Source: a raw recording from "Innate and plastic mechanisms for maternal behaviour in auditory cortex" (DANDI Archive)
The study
The authors image calcium in excitatory or inhibitory neurons of the auditory cortex of female mice while playing tones, recorded pup distress calls, or calls morphed in tempo. 'Prototypical' calls have the most common interval between syllables. Virgin females are imaged before and during co-housing with a mother and litter.

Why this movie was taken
It is one of many recordings made to follow the same mouse across stages (naive, first retrieval, 24 h later), with retrieval tested every 12 h. This is mouse NV37 (C57BL/6 virgin), at first retrieval. In vivo two-photon imaging of a calcium indicator (not named) in excitatory neurons; a cell brightens as calcium rises with firing. The session name lists calls j1a and j3a (non-prototypical) and j8a (prototypical); sound times are not stored. One grey panel, about 0.26 s per frame, 0 to 59.14 s, an excerpt from late in a 1,220-frame recording (raw frames 971-1204). Running mean of 3 frames (0.8 s) and light smoothing, so fast changes are blurred; fixed contrast, gamma 0.85, enlarged 1.5-fold. No motion or bleaching correction; scale unknown; the picture may be rotated or mirrored. Not chosen for its content, so it may be uneventful.

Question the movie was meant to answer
Do excitatory neurons change in brightness while prototypical and non-prototypical calls are played at this stage, and which ones?

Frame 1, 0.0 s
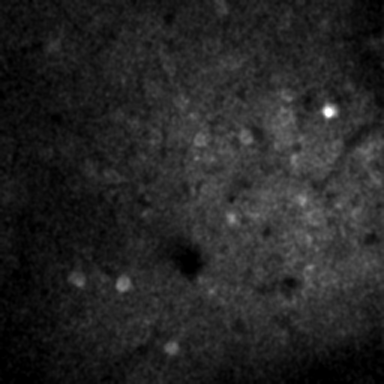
The excitatory (pyramidal) neurons of this virgin female's auditory cortex fire when sound-driven input from the thalamus and neighbouring cortical cells outweighs local inhibition. Each burst opens voltage-gated calcium channels, and the indicator brightens within a fraction of a second, then fades over a second or so as pumps clear the calcium. In other work, cortical responses to pup calls are shaped by maternal experience and oxytocin. Here, at NV37's first retrieval, the experiment asks whether prototypical and non-prototypical call tempos drive these neurons, and which ones.

At this moment most of the population looks quiet. A few round somata stand only modestly above the surrounding neuropil, the mesh of dendrites and axons whose pooled calcium signal gives the diffuse glow. Several show a fainter centre, as expected when the indicator is kept out of the nucleus. One compact cell far outshines the rest. It could be firing strongly, but a single frame cannot separate this from heavy indicator expression or an unhealthy, calcium-loaded cell; a rapid decay would favour firing. The dark round gaps and the dark oblique band are probably blood vessels, which carry no indicator. Uneven neuropil glow may reflect expression or depth, so resting brightness does not rank cells by activity.

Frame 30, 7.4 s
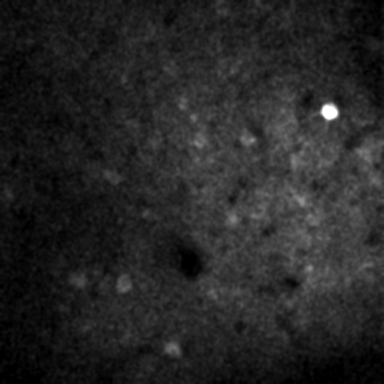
The brightest neuron has just taken in a large pulse of calcium, most likely from a burst of action potentials opening its voltage-gated channels. Its soma dimmed slightly over the first 3.6 to 4 s, crept back to its starting level by about 5.6 s, then rose steeply from 6.1 s and reached the display ceiling by about 6.9 s, so its true peak is hidden. The slow recovery may mean a few scattered spikes before the burst. Faint thin threads now appear beside the soma and are probably proximal dendrites sharing the calcium rise.

This jump makes a fixed bright deposit or a simply overexpressing, inactive cell less likely, though the high starting level could still reflect heavy expression or calcium loading. A focus shift is a poor explanation, because neighbouring somata and the surrounding neuropil show no matching increase, and vessels and quiet cells keep their places.

Elsewhere a midfield soma and a few compact spots brighten briefly and weakly at about 2 to 3 s, but no other cell body changes much, so the strong response is confined to one cell. Without sound times, it could be call-evoked or spontaneous.

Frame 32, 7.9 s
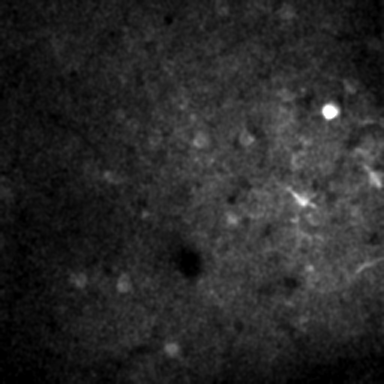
A group of neurons has probably begun to fire together. Between 7.4 and 7.9 s a slender soma with tapering processes at both ends lights up, an elongated cell near the oblique vessel brightens beside it, and a separate thin curved process appears, so calcium is rising within the same half second in cells that lie well apart. A dim soma next to the brightest neuron and another at the far edge of the field only begin to rise. The slender soma and its processes brighten together, as expected when spikes travel back into the dendrites and open calcium channels there.

Movement of the brain is a weaker explanation. The cortex moves sideways by less than a tenth of a soma's width, and the vessels and quiet somata between the brightening cells keep their places and outlines. A startle or other arousal could still accompany the firing, since sounds as well as spontaneous twitches can move a mouse and modulate auditory cortex cells (PMC13326863).

The brightest neuron, which fired about a second earlier, remains at the display ceiling, so its decay cannot be judged. A shared input could explain the near-simultaneous onsets, but no call time is available.

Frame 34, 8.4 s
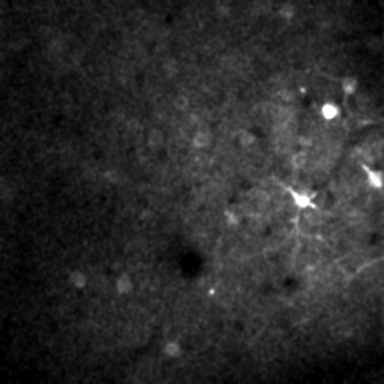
The firing now spreads across a larger group, and spikes have probably carried calcium deep into the dendrites. The slender cell shows a full, saturated soma with several processes, one descending and branching, and its elongated neighbour by the oblique vessel nears the ceiling too. A soma near the brightest neuron more than doubles in brightness and shows thin neurites, a cell at the far edge of the field rises, and two compact spots light up, perhaps dendrites or axon swellings crossing the plane. Each passes half of its rise between about 7.9 and 8.5 s.

The neuropil glow also starts to climb, most clearly around these cells, as many fine dendrites and axons take in calcium. The large vessel and the quiet ring-shaped somata stay where they were, so cells are becoming active in a nearly fixed plane; a small depth change could add a little to the finest processes.

This looks like a brief shared volley. The three-frame average stretches the onsets, so the order within the half second is uncertain, and the brightest neuron stays at the ceiling. A call, an arousal event or spontaneous network activity could each recruit such a group.

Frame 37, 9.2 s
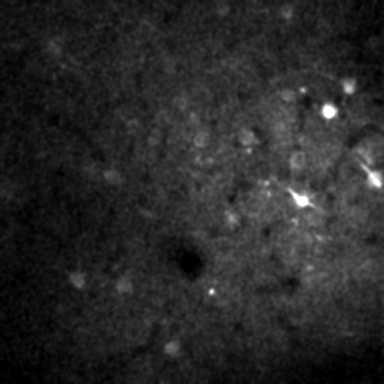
The cells of the volley now reach their peaks one after another, and the first of them is probably starting to clear calcium from its thinnest branches. The slender soma peaks at about 8.4 s, the elongated cell by the oblique vessel at about 8.7 s, and the soma beside the brightest neuron with one of the compact spots at about 9.0 s. Over the 0.8 s to 9.2 s the slender cell loses its descending branch and side process while its soma stays at the display ceiling. Thin dendrites, with more membrane per volume, usually clear calcium faster than somata, and this order fits that.

Meanwhile new puncta appear beside the slender cell's process and below a quiet ring-shaped soma, so other neurites are still joining. The neuropil glow peaks near 8.7 s and then falls. The vessels and quiet somata hold their positions, which makes calcium entry and clearance the simpler reading for both the fading and the new puncta.

The brightest neuron is still saturated, so its calcium decay remains hidden. The staggered peaks may reflect different burst lengths in cells that share an input. None of this can yet be credited to a call.

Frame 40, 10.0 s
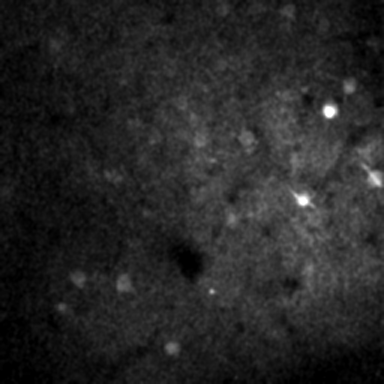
The neurons of the volley are now clearing calcium, each at its own pace. From 9.2 to 10.0 s the branched slender cell dims slowly and its tapering processes thin, its neighbour by the oblique vessel falls faster and drops below the display ceiling, and the soma beside the brightest neuron loses much of its extra brightness. Of the two compact spots, the one near the brightest neuron almost vanishes while the other weakens. Pumps and exchangers in the membrane would produce this spread of rates: a cell that stops firing recovers sooner than one that keeps adding spikes, and thin neurites recover before somata.

The neuropil glow also returns to its earlier level, so the whole episode lasted about 2 s in the fine processes and longer in the cell bodies. The vessels keep their places, which argues against the plane having moved.

Beside the paired somata across the field, a small compact body begins to brighten just as the others fade, so it does not belong to the same volley. The brightest neuron barely changes and remains saturated, and a slow calcium decay could still be hidden.

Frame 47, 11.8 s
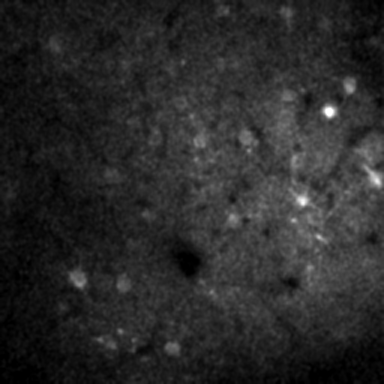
Two cells beside the paired somata have probably fired one after the other, while the earlier volley fades. The small body peaks at about 10.5 s and then dims; an angular soma with short processes follows, is brightest near 11.0 s, and fades to a patchy outline by 11.8 s. From about 11 s a scatter of puncta and short neurite pieces lights up beside the angular soma. Each brightens and dims in its own place within a second or so, as brief bursts or local calcium entry would.

The branched slender cell keeps losing brightness until about 11.5 s. The elongated cell by the oblique vessel also falls until then and turns upward at 11.8 s. One of the paired somata starts to brighten at the same moment, and new puncta and a short neurite segment appear below the branched slender cell. A reversal shared by distant cells points to fresh input more than to clearance or a depth change, because vessels and quiet somata stay put.

The brightest neuron's saturated core has shrunk gradually, probably a first sign of calcium falling after its earlier burst. No call can be assigned.

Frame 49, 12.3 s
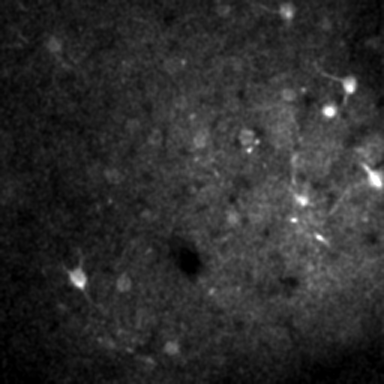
A second and larger volley is under way, probably because a shared input is driving scattered neurons together. From 11.8 to 12.3 s one of the paired somata brightens steadily and shows dendrites on opposite sides, while its neighbour barely changes. The soma beside the brightest neuron extends two clear processes, a cell at the far edge of the field does so too, and the elongated cell by the oblique vessel climbs again. Most pass half of their rise within about a quarter of a second of one another. Several of them, including that soma, the edge cell, the elongated cell and two neurite points below the slender cell, also took part in the volley near 8 to 9 s.

The neuropil glow rises across the field to its highest level so far, as many unresolved dendrites and axons take in calcium. The vessels and quiet somata keep their positions, so movement could contribute only slightly.

Membership is selective. The branched slender cell, prominent in the first volley, rises little now, although a thin process appears above it, and the paired neuron that joins now was almost silent then. The brightest neuron keeps a saturated core and does not join clearly. A repeat about 4 s after the first volley could follow sounds, arousal or spontaneous network activity; call times are unknown.

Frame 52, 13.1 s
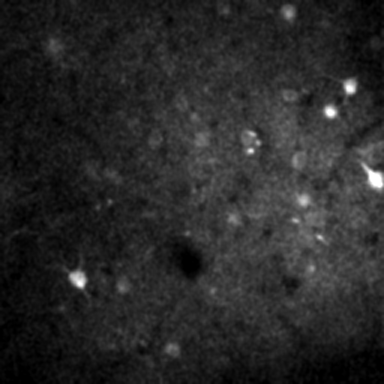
The second volley is reaching its peak and starting to fade, with calcium leaving the thin processes first. The soma beside the brightest neuron peaks at about 12.5 s, and the active paired soma and the elongated cell by the oblique vessel at about 12.8 s. By 13.1 s the soma beside the brightest neuron and the cell at the field's edge have lost most of their processes, yet both cell bodies stay bright. The branched slender cell dims to a small round body, and the puncta and neurite segment below it fade. Rapid clearance from narrow neurites, which have much membrane for their volume, explains this order.

Bright patches sit around the rim of another, otherwise quiet soma and reach their peak at about 12.5 to 12.8 s. They are probably neurites or axon swellings of other active cells passing close to it, since the soma itself rises only slightly.

The neuropil glow falls steeply from its peak at 12.3 s. The dark vessels and the ring-shaped soma stay in place, so the fading does not need a change of depth. The elongated cell remains saturated and the brightest neuron's core is still bright, so neither decay can be read well.

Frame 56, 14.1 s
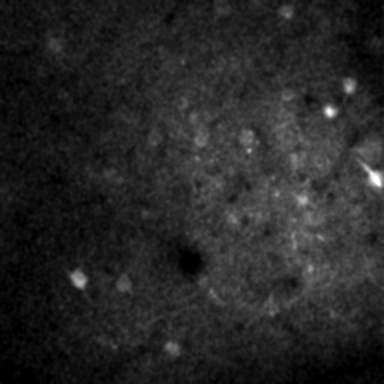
The neurons of the second volley are now clearing calcium together. From 13.1 to 14.1 s the soma beside the brightest neuron loses much of its extra brightness and its remaining process, and the bright cell at the far edge fades as its dendrites disappear. The active paired soma dims too, while the elongated cell by the oblique vessel only begins to come down from the display ceiling. Since the somata keep their places and their dendrites faded first, calcium extrusion after firing is the natural reading. The patches around the quiet soma's rim shrink at the same time.

The brightest neuron now dims clearly as well, so the burst that began at 6 to 7 s is winding down after several seconds. Such a long plateau suggests continued spiking, or strong calcium buffering in this cell.

A new, weak response appears as the others fade: curved thin processes beyond the round dark vessel and a faint soma near the small dark vessel brighten from about 13.8 s. They probably belong to active cells that stayed out of the volley. The ring-shaped soma is still there, only patchier against the noise. No call can be assigned.

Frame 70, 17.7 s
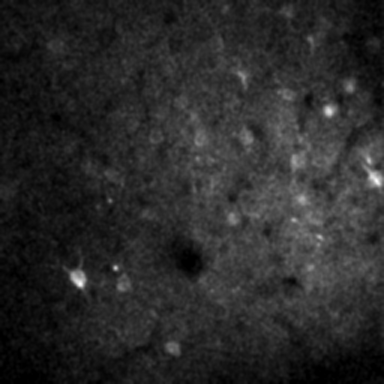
Several neurons first clear calcium, then a different subset probably fires. From 14.6 to 16.4 s the brighter of the paired somata and the elongated cell by the oblique vessel dim steadily, while the brightest neuron holds briefly and then dims. Vessels and quiet somata keep their shapes, so this fading suits calcium extrusion after firing.

From about 17.4 s that paired soma brightens sharply, nearly doubling by 17.7 s, and its dendrites reappear, as when spikes carry calcium into them. Its partner barely changes, but a compact spot, probably a dendrite or axon swelling, lights up between them. A compact body beside the elongated cell brightens too, the elongated cell itself recovers slightly, and branched processes faint at 17.2 s strengthen across the field. Two neurite points below the branched slender cell rise at the same moment, as they did near 8.4 and 12.3 s. The soma beside the brightest neuron and the cell at the field's edge, members of both earlier volleys, stay quiet.

This is a third shared episode with partly new membership. The onsets near 8, 12 and 17.5 s are separated by about 4 and 5.5 s. Sound presentations, arousal or spontaneous volleys could all produce that, and three irregular intervals cannot decide.

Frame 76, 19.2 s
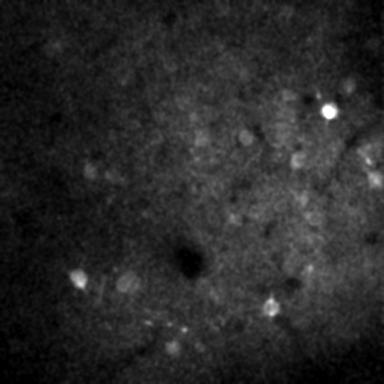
The first subset of neurons is probably clearing calcium as others take it in. The brighter paired soma peaks at about 18.2 s, then dims; most of its dendrites fade while a descending one with a side branch briefly sharpens around 18.2 to 18.7 s. The compact body beside the elongated cell peaks at the same time and fades, as do the branched processes across the field. The brightest neuron reverses its decline: it starts brightening at about 18.4 s and its soma is close to saturation by 18.9 s, while its neighbour dims, so renewed firing is likely.

Near the small dark vessel, an almost invisible neuron emerges as a ring by 18.9 s and strengthens by 19.2 s, its cytoplasm surrounding a dimmer nucleus. A burst can light a weakly labelled cell this way. Beside the dim paired soma, a second cell body lights up so close that the pair member looks broader, another quiet soma appears across the field, and a row of puncta, probably neurites, emerges nearby. These are separate spots of new calcium, since the somata and vessels around them keep their places.

This group differs from the one active at 17.7 s, so the cortex hands activity between subsets within about a second and a half. No call can be assigned.

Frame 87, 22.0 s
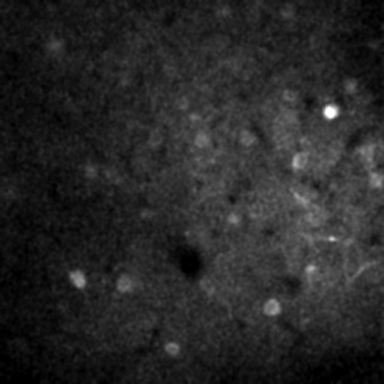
The weakly labelled neuron beside the small dark vessel is probably clearing calcium after a burst. Its soma peaks at about 19.7 s and then dims steadily, losing half of its rise in nearly 3 s, while the tapering process, probably the base of a dendrite, shortens and is gone by 22.0 s, leaving a round body with a fainter centre. Thin dendrites can clear calcium faster than the soma, which fits that order.

Other cells follow the same course: the soma lit beside the dim paired neuron and the quiet soma that appeared across the field both peak near 19.7 s and fade, and the row of puncta goes with them. The brighter paired soma dims and then brightens slightly around 21 s.

Neurites light up as these cells fade. A thin process with one bright swelling emerges from about 20 s and a curved one nearby soon after; both are strongest around 21 s, as the neuropil glow also peaks, and then weaken. Dendrites or axons of active cells outside the plane could do this. A short slanting process appears at the branched slender cell's site by 22.0 s. The brightest neuron stays near saturation, its core only slightly smaller. These staggered changes do not look like one shared volley.

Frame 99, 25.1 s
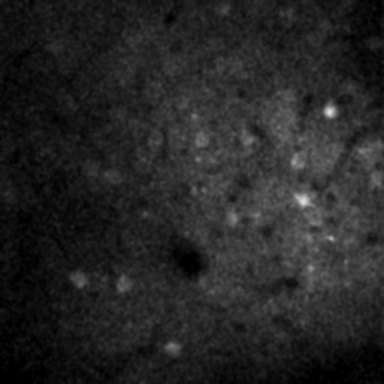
The branched slender neuron fires again, more weakly than at 8 s, while cells from the last few seconds clear their calcium. The short process seen at its site at 22.0 s fills out into its familiar soma, which brightens from 22.5 s, peaks at about 23.6 s, dims until 24.6 s and then rises again. Two short bursts about 2 s apart would explain this, each adding calcium before the pumps have removed the last. Its dendrites stay mostly dark, as if fewer spikes invaded them than in the earlier burst.

The brightest neuron dims steadily from 22.0 s and its saturated core is almost gone by 25.1 s, giving its clearest decline since the renewed rise near 18.4 s. The weakly labelled neuron beside the small dark vessel fades back toward the neuropil by about 24 to 25 s, and the brighter paired soma falls to its partner's level. All of this suits calcium extrusion after firing, with vessels and quiet somata unchanged.

The bright neurite swelling brightens again at about 24.6 s, just as the slender soma dips, so it probably belongs to another cell. Activity is now sparse and staggered, and no call can be assigned.

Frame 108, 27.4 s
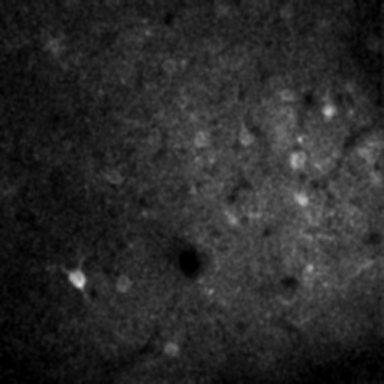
One of the paired neurons has probably fired another burst, with calcium rising in its soma and spreading into its dendrites. Its soma holds low until about 26.4 s, begins brightening by 26.6 s, and nears the display ceiling by 27.4 s. Ascending and descending dendrites emerge by 27.1 s. The soma was already in view, while its partner dims slightly, so a depth change alone explains this poorly. This appears to be the same cell that rose near 12.3 and 17.7 s. The gaps of about 5 and 10 s keep a 5 s rhythm with one missed response possible, but call timing remains unknown.

The branched slender neuron brightens first, peaking at about 25.6 s, then fades, so it does not share this burst. The ring-shaped soma above it begins to brighten by 27.1 to 27.4 s, and the neuropil glow rises across the field with the paired cell, which hints that a wider input reaches the area even though few somata respond strongly. A quiet soma gains a tapering process, probably a dendrite taking in calcium.

The bright neurite swelling fades and the brightest neuron keeps dimming slowly, both consistent with calcium clearance.

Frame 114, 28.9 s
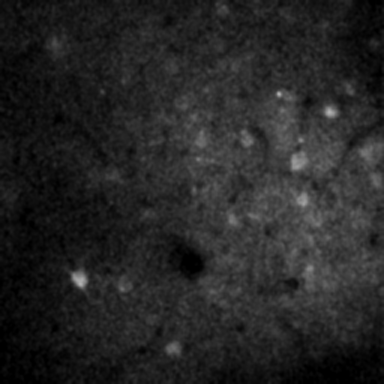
The active member of the pair has probably stopped its burst and is now pumping calcium back out. Its soma goes on brightening to a peak at about 27.9 s, then dims steadily to 28.9 s but stays well above its partner. The dendrites fade too, the descending one almost completely, as expected where a thin process has a lot of membrane for its volume. The partner never brightens, so input or excitability differs between these neighbours.

The ring-shaped soma in midfield takes in calcium at nearly the same time: it brightens from about 27 s, peaks near 28.2 s and then weakens, its whole cell body filling in as the rise swamps the darker nucleus. The soma beside the brightest neuron shows a small rise that also peaks near 28.2 s, and the neuropil glow peaks just before. These shared times suggest a modest common input, strong in one cell and weak in others.

A bright spot appears beside another soma by 28.7 s, after the rest have peaked, and is probably a neurite of a different cell. The branched slender neuron goes on dimming. Nothing here identifies a call.

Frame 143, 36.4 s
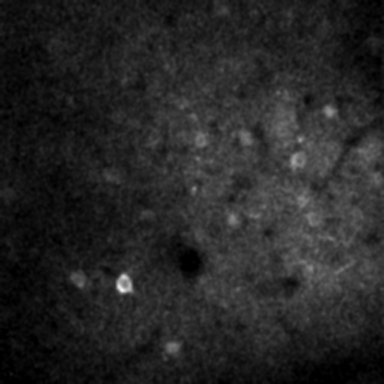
The previously quiet member of the pair has now probably fired a strong burst, while its neighbour finishes clearing calcium. The quiet cell stays dim through 35.1 s, then by 36.4 s its cytoplasm is a bright ring around a darker nucleus. Its faint outline was already in view, and the large vessel beside it barely changes, so calcium entry explains this better than a depth shift. My 28.9 s suggestion of differing input or excitability still fits, but this cell is clearly able to respond.

The neighbour dims until about 29.4 s, brightens slightly again at 30.5 to 31 s, and then takes until 36.4 s to approach its resting level. That is slow for a single burst, so further low-rate spiking or heavy calcium buffering is likely. This small rise comes only about 3 s after its last burst, which weakens the 5 s rhythm further. The branched slender neuron also brightens weakly near 29.2 s and fades.

Across the field, a beaded, branched neurite appears by 33.8 s and has largely faded by 36.4 s. It includes the swelling that lit up near 21 s, so it is probably a resident process taking in calcium again. No call can be assigned.

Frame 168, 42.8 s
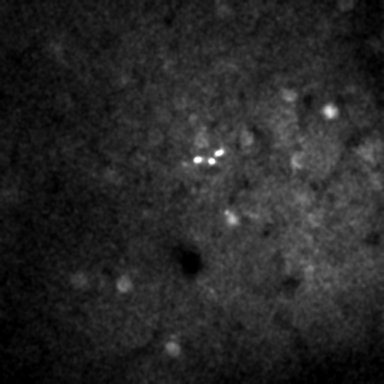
Three spots along what is probably one dendrite or axon have just filled with calcium, after separate neurons fired in turn. The spots stay at their faint resting level until about 41.5 s, pass half of their rise together at 42.0 to 42.2 s, and are saturated by 42.8 s. The somata around them barely change, so calcium entry explains this well. Spikes arriving from a cell outside the plane, or a local dendritic event, could cause it.

The brightest neuron, dim since about 30 s, fires again: its soma doubles in brightness between 37.9 and 38.9 s, stays near the ceiling until about 40.5 s, and falls clearly by 42.8 s. A midfield soma fires twice, peaking at about 37.6 s and again near 41.5 s. The first burst ends just as the brightest neuron begins. A patch of thin neurites lights around 37 s, probably fine processes of cells outside the plane.

The newly active member of the pair loses about half of its extra brightness by 38 s and the rest slowly, which supports the burst inferred at 36.4 s, while its neighbour shows a small rise near 38 s. These staggered responses argue against one shared volley; no call can be assigned.

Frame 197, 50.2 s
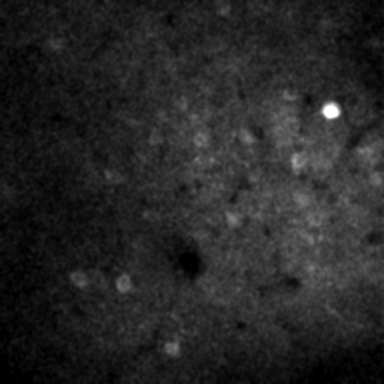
The brightest neuron has probably begun another strong burst, with calcium entering faster than its pumps can remove it. Its soma dims slowly until 47.6 s, brightens by 48.1 s and is saturated by about 49.7 s, while nearby somata and the large vessel barely change, so drift is a poor explanation. The rise spans more than a second, which suggests repeated spiking, though the saturation hides its peak.

The three-spot neurite clears its calcium more slowly than most cells, from saturation at 42.8 to 43 s to almost nothing at 50.2 s. Its third site loses half of its rise in about 2.3 s and the first in about 3.3 s, and a faint link between spots supports a single process. So long a tail suggests continuing spikes or local buffering.

The elongated cell by the oblique vessel, quiet since it recovered from the early volleys, fires again: it rises from 43.8 s, peaks at about 44.5 s with its tapering process visible, and loses half of that in nearly 2 s. Two puncta below the paired somata are bright at 44.0 s and gone by 46.6 s, close to the same moment. Activity stays sparse and staggered, and no call can be assigned.

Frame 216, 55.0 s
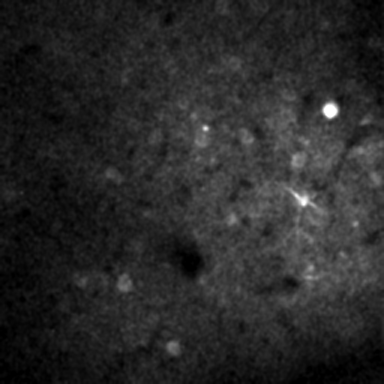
The branched slender neuron has probably just fired a burst, with spikes carrying calcium into its dendrites as well as its soma. At 54.3 s its site barely differs from the neuropil; by 55.0 s the soma is near the display ceiling, with tapering processes at both ends and a faint descending dendrite that forks. The large vessel and most neighbouring somata keep their shape, so a depth shift alone explains this poorly. This is the cell that fired at 7.9 to 8.4 s, with the same branches filling in the same way, and more weakly at 22 to 26 s.

A compact spot beside a quiet ring-shaped soma and a short neurite near the small dark vessel also brighten by 55.0 s, and the neuropil glow rises slightly; they could be parts of other active cells sharing its input. The elongated neighbour by the oblique vessel, which fired with it at 8 s, rises only faintly now.

The brightest neuron's saturated core shrinks until about 52.7 s, then broadens by 54.3 s, suggesting renewed spiking before the branched cell responds. The paired soma that fired repeatedly earlier fades to near-background. Without sound times, no call can be assigned.

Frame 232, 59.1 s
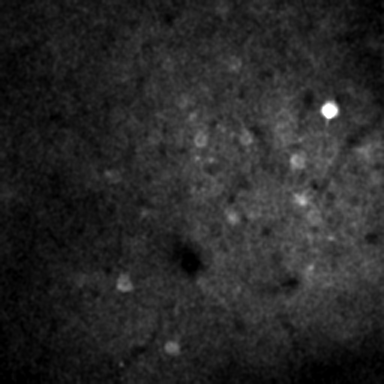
The branched slender neuron has probably ended its burst and is pumping calcium back out. Its soma saturates and its dendrites are fullest at about 55.6 to 55.8 s. The forked descending dendrite is nearly gone by 57.1 s and the tapering processes shorten next, leaving a soft, dim soma by 59.1 s. Thin dendrites clearing before the soma fits their greater membrane area per volume, and the ring-shaped neighbour and large vessel hold their shapes.

The paired neuron that fired at 36.4 s brightens again, more weakly, peaking at about 56.1 s, just after the slender cell, and fades slowly. Its partner stays near background, so the two remain separate.

The brightest neuron's core shrinks until about 58 s, then broadens by 59.1 s as a thin process appears below it, suggesting renewed spiking as the branched cell recovers. The compact spot beside the quiet ring-shaped soma disappears by about 57.9 s, and thin neurites near the small dark vessel show only around 57.1 s, probably local calcium in processes of other cells.

Across the movie, a few neurons fire repeatedly, together in brief early volleys and mostly at different times afterwards. Without sound times, neither call type can be credited.

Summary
Excitatory neurons in the auditory cortex brighten when spikes open calcium channels and dim as pumps remove the calcium. In this virgin female, most cells stayed near rest. Two volleys stand out, near 8 to 9 s and 12 to 13 s: about a dozen cells and neurites rose within half a second of one another as the neuropil glow rose around them. Smaller shared episodes came near 17.7 and 28 s; later activity was sparser and staggered. The branched slender neuron fired in the first volley, weakly at 22 to 26 s, and strongly at 55.0 s, its dendrites clearing before its soma. The elongated cell by the oblique vessel joined both volleys and fired again at 44.5 s. The brightest neuron rose at 6 to 7 s, faded by 17.7 s, and rose again from 18.4, 37.9 and 47.6 s, staying high to the end. One paired neuron fired near 12.3, 17.7 and 27.4 s, its partner near 36.4 s and weakly at 56 s. A neurite lit at three spots by 42.8 s and faded over about 7 s. The cortex moved sideways by less than a tenth of a soma's width, and quiet somata and vessels held their places, so movement explains little of this; very small depth changes cannot be excluded.

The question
This movie answers the question only partly. Some excitatory neurons do change brightness during the recording: the brightest neuron (7.4, 19.2, 38.9, 50.2 s), the branched slender neuron (8.4, 23.6, 55.6 s), the elongated cell (8.7, 12.8, 44.5 s), the soma beside the brightest neuron and the cell at the far edge (both 9.0 and 12.5 s), one paired neuron (12.8, 18.2, 27.9 s) and its partner (36.4 s). Most other somata change little, as expected where sounds drive strong firing in under 5% of auditory cortex neurons at any instant, measured in awake rats (PMC2214813). Whether any of this is driven by prototypical or non-prototypical calls cannot be answered at all, because sound times are missing. The shared episodes come at irregular intervals of about 4 to 10 s. One stage also cannot show an effect of experience, although in other co-housed virgins responses to pup calls grew up to the onset of retrieval (PMC8387235).

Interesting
1. The volleys near 8 and 12 s shared several members, but the slender neuron dominated the first and one paired neuron joined only the second. A common input could come from a call, or from arousal and twitching, which modulate a subset of auditory cortex neurons (PMC13326863). I am confident of the joint timing, not of its cause. Call onsets with video of the face and body would separate them.

2. The paired neurons sit close together but fire separately: one has dendrites lit at 17.7 s while its partner stays dim, and the partner rises alone near 36.4 s. Different inputs or excitability could explain this. I am confident they differ in timing, but not why. Motion-corrected traces aligned to call onsets, over many trials, would test it.

3. The brightest neuron stays elevated for many seconds, then dims and rises again. It could spike in prolonged bouts, or buffer calcium strongly because of heavy indicator expression or poor health. I am fairly sure that real calcium changes occur. Unsaturated raw traces, targeted recording of its spikes and repeat imaging on later days could separate these.

4. The three-spot neurite lit up by 42.8 s with no active soma attached in view. It may belong to a cell outside the plane or show a local dendritic event; my confidence in either is low. Fast volumetric imaging with a calcium-independent structural marker would trace it.

